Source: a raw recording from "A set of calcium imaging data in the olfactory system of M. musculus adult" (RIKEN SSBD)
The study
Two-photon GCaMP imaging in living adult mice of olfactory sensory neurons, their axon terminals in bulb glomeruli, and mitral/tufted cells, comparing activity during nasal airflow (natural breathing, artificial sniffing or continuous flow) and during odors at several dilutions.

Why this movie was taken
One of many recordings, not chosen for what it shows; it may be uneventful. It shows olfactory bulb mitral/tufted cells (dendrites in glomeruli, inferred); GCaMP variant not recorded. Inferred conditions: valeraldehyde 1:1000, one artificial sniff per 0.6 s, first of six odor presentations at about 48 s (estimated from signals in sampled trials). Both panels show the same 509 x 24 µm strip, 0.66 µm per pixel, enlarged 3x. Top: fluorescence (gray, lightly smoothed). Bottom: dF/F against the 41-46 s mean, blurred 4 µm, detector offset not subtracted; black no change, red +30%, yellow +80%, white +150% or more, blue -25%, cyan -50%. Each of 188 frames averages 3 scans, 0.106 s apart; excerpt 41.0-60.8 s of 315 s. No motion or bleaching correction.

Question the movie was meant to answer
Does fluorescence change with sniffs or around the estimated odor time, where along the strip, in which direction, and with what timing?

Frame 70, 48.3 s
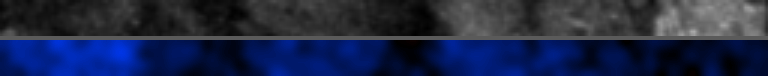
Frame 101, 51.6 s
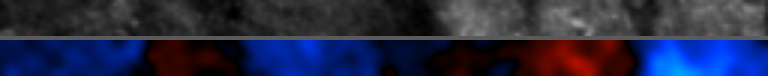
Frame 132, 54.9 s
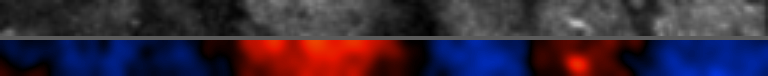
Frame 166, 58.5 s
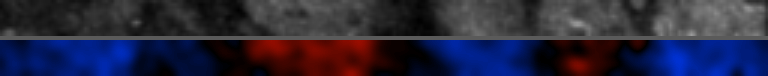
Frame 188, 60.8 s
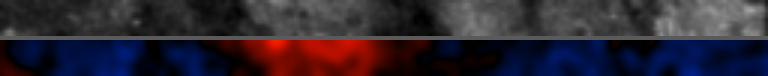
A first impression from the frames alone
After odor, one glomerulus gains sniff amplitude without a phase change while another moves earlier in the sniff. Seen: the middle tufts cycle from about 10% to 70% above their mean near 54.9 s at almost unchanged phase. The glomerulus before the brightest was slightly below its mean at the 45.4 and 46.6 s phase, but is well above it at about the same phase at 55.6, 56.2 and 56.8 s. Earlier notes measured its change from following the dim end to leading it by 0.05-0.08 s. Inference: odor can alter gain and timing separately in different glomeruli. Stronger input reaching threshold sooner, weaker inhibition or lingering odor could each contribute.

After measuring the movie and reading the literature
After odor, one glomerulus peaks earlier each sniff
In one recording of a mouse's olfactory bulb, starting about 2 to 3 seconds after an inferred odor response, one glomerulus peaked about 90 ms earlier in all 13 of the 0.6 s sniffs measured, while a neighbor roughly doubled its sniff signal with only a small change in timing.

What could not be tested comes first: there is one odor presentation in one strip, no stimulus trace, no repeat, no blank and no sensory-terminal recording. The change in timing is measured; its cause is not.

Before odor, each glomerulus rises and falls with the 0.6 s artificial sniff at its own steady time. After a two-peaked response at about 49-50 s and a dip, the rhythm returns. The middle glomerulus comes back with a sniff oscillation 2.4 times larger, later 1.9 times, more than its mean rises. Its phase moves only 5-13 ms, although that small drift is real: 9 of 13 sniffs are earlier than any before odor. The glomerulus before the brightest loses a quarter to a third of its oscillation and peaks 89-97 ms earlier; 13 of 13 sniffs after 53 s are earlier than all 12 before odor. The reader's 0.05-0.08 s lead was measured against the dim left end, which itself shifted.

Removing the flaring process leaves the shift, and surrogates with a slow rise, scaling or saturation do not create it. Peak and trough both advance. Trend order barely matters, and fine texture argues against a large focus change. Averaging three scans per 0.106 s frame can blunt amplitude but treats all frames alike, so it cannot move phase only after odor (inference). The excerpt does limit the claim: it ends at 60.8 s, so recovery and repetition are unseen.

Several measurements count against a simple reading. The rhythm first returns at ordinary phase, 88-101 ms at 51.2-52.5 s, and advances only as the late rise builds. By 59.9 s the mean is nearly recovered and the phase still 70-85 ms early, but part of the shift may be returning. Other glomeruli move too, up to tens of milliseconds: 8 of 13 sniffs are early in the brightest, 5 of 13 in R1, and 7 of 13 late in the left end. Gain and timing are therefore separable by degree, not cleanly assigned to different glomeruli.

Falling amplitude with an earlier trough favors a rebalancing of early and late drive, perhaps inhibition, over stronger input reaching threshold sooner. Lingering odor remains a fair rival, because both glomeruli also rise late under continuous airflow.

The nearest paper opened, PMC7378796, already shows odor changing tufted-cell rate at fixed timing while advancing mitral cells. What is left as new is the split between whole glomeruli and its persistence after the response. The probable source paper could not be read and may plot related shifts.

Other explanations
1. Slow baseline rise, scaling or saturation: simple forms excluded. Additive, multiplicative, compressive and continuous-flow-trend surrogates stay at 95-103 ms against 5-9 ms observed. ~2%.
2. Flaring process alone: excluded; flanks shift 95->9 and 102->5 ms. <2%.
3. Pump timing or common clock shift: no common 90 ms shift; R1 sniffs span 146-177 ms after against 160-175 before. <1%.
4. Neighbor bleed-through: subtracting 10-30% of R1 or G leaves an 88-101 ms advance. ~2%.
5. Focus change bringing in another tuft: texture stays 0.92-0.95 on the flanks, but with the process included it falls to 0.82-0.89, and slight axial motion or an overlapping out-of-focus structure is not excluded. ~6%.
6. Lingering odor or renewed input reaching threshold sooner: fits the 2-3 s lag, the late rise (also under continuous flow) and the partial return; lower amplitude, earlier trough and early phase near a recovered mean fit less well. ~22%.
7. Sensory-neuron adaptation or changed mechanosensory input: untested. ~15%.
8. Spontaneous state drift unrelated to odor: pre-odor phase is steady for 7.7 s, but only one event is seen and the shift starts late. ~7%.

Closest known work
NEAREST OPENED: PMC7378796, mouse patch recordings: odor makes putative tufted cells change rate at nearly fixed timing (150 vs 160 ms) while putative mitral cells advance (268.6 -> 206.7 ms), attributed to overcoming baseline inhibition. Same: gain-versus-phase split and a comparable advance. Left as new: split between whole glomerular tufts, falling amplitude, and a shift seen during about 8 s after the odor response (one presentation).
PMC6597857 (passages): diverse inhalation-linked latencies in mitral/tufted cells; small post-odor transients put down to incomplete clearance, which supports rival 6.
PMC4672005 (passages): latency and amplitude change with concentration and adaptation across sniffs in awake mice; within odor, spikes.
PMC8059884, PMC8578712 (search entry only): diverse glutamate dynamics onto mitral/tufted cells.
PMC3761593 (odor afterimage) and PMC3636718 (mitral/tufted): not in the open collection; unread leads.

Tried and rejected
Excluding the flaring process; additive, scaling, saturating and continuous-flow surrogates; neighbor subtraction. Row bands, lateral motion, color panel. Column phase map (its motion step crashed and was replaced). Single-sniff counts, trend-order sensitivity, texture/focus check. Withdrawn from my first draft: that other glomeruli 'stay within 8 ms'; this held only for block averages of two regions. Also narrowed: 'at least 10 s' to the excerpt end. Not possible: unaveraged scans, other five presentations, blank trials, sensory terminals, axial motion proper.

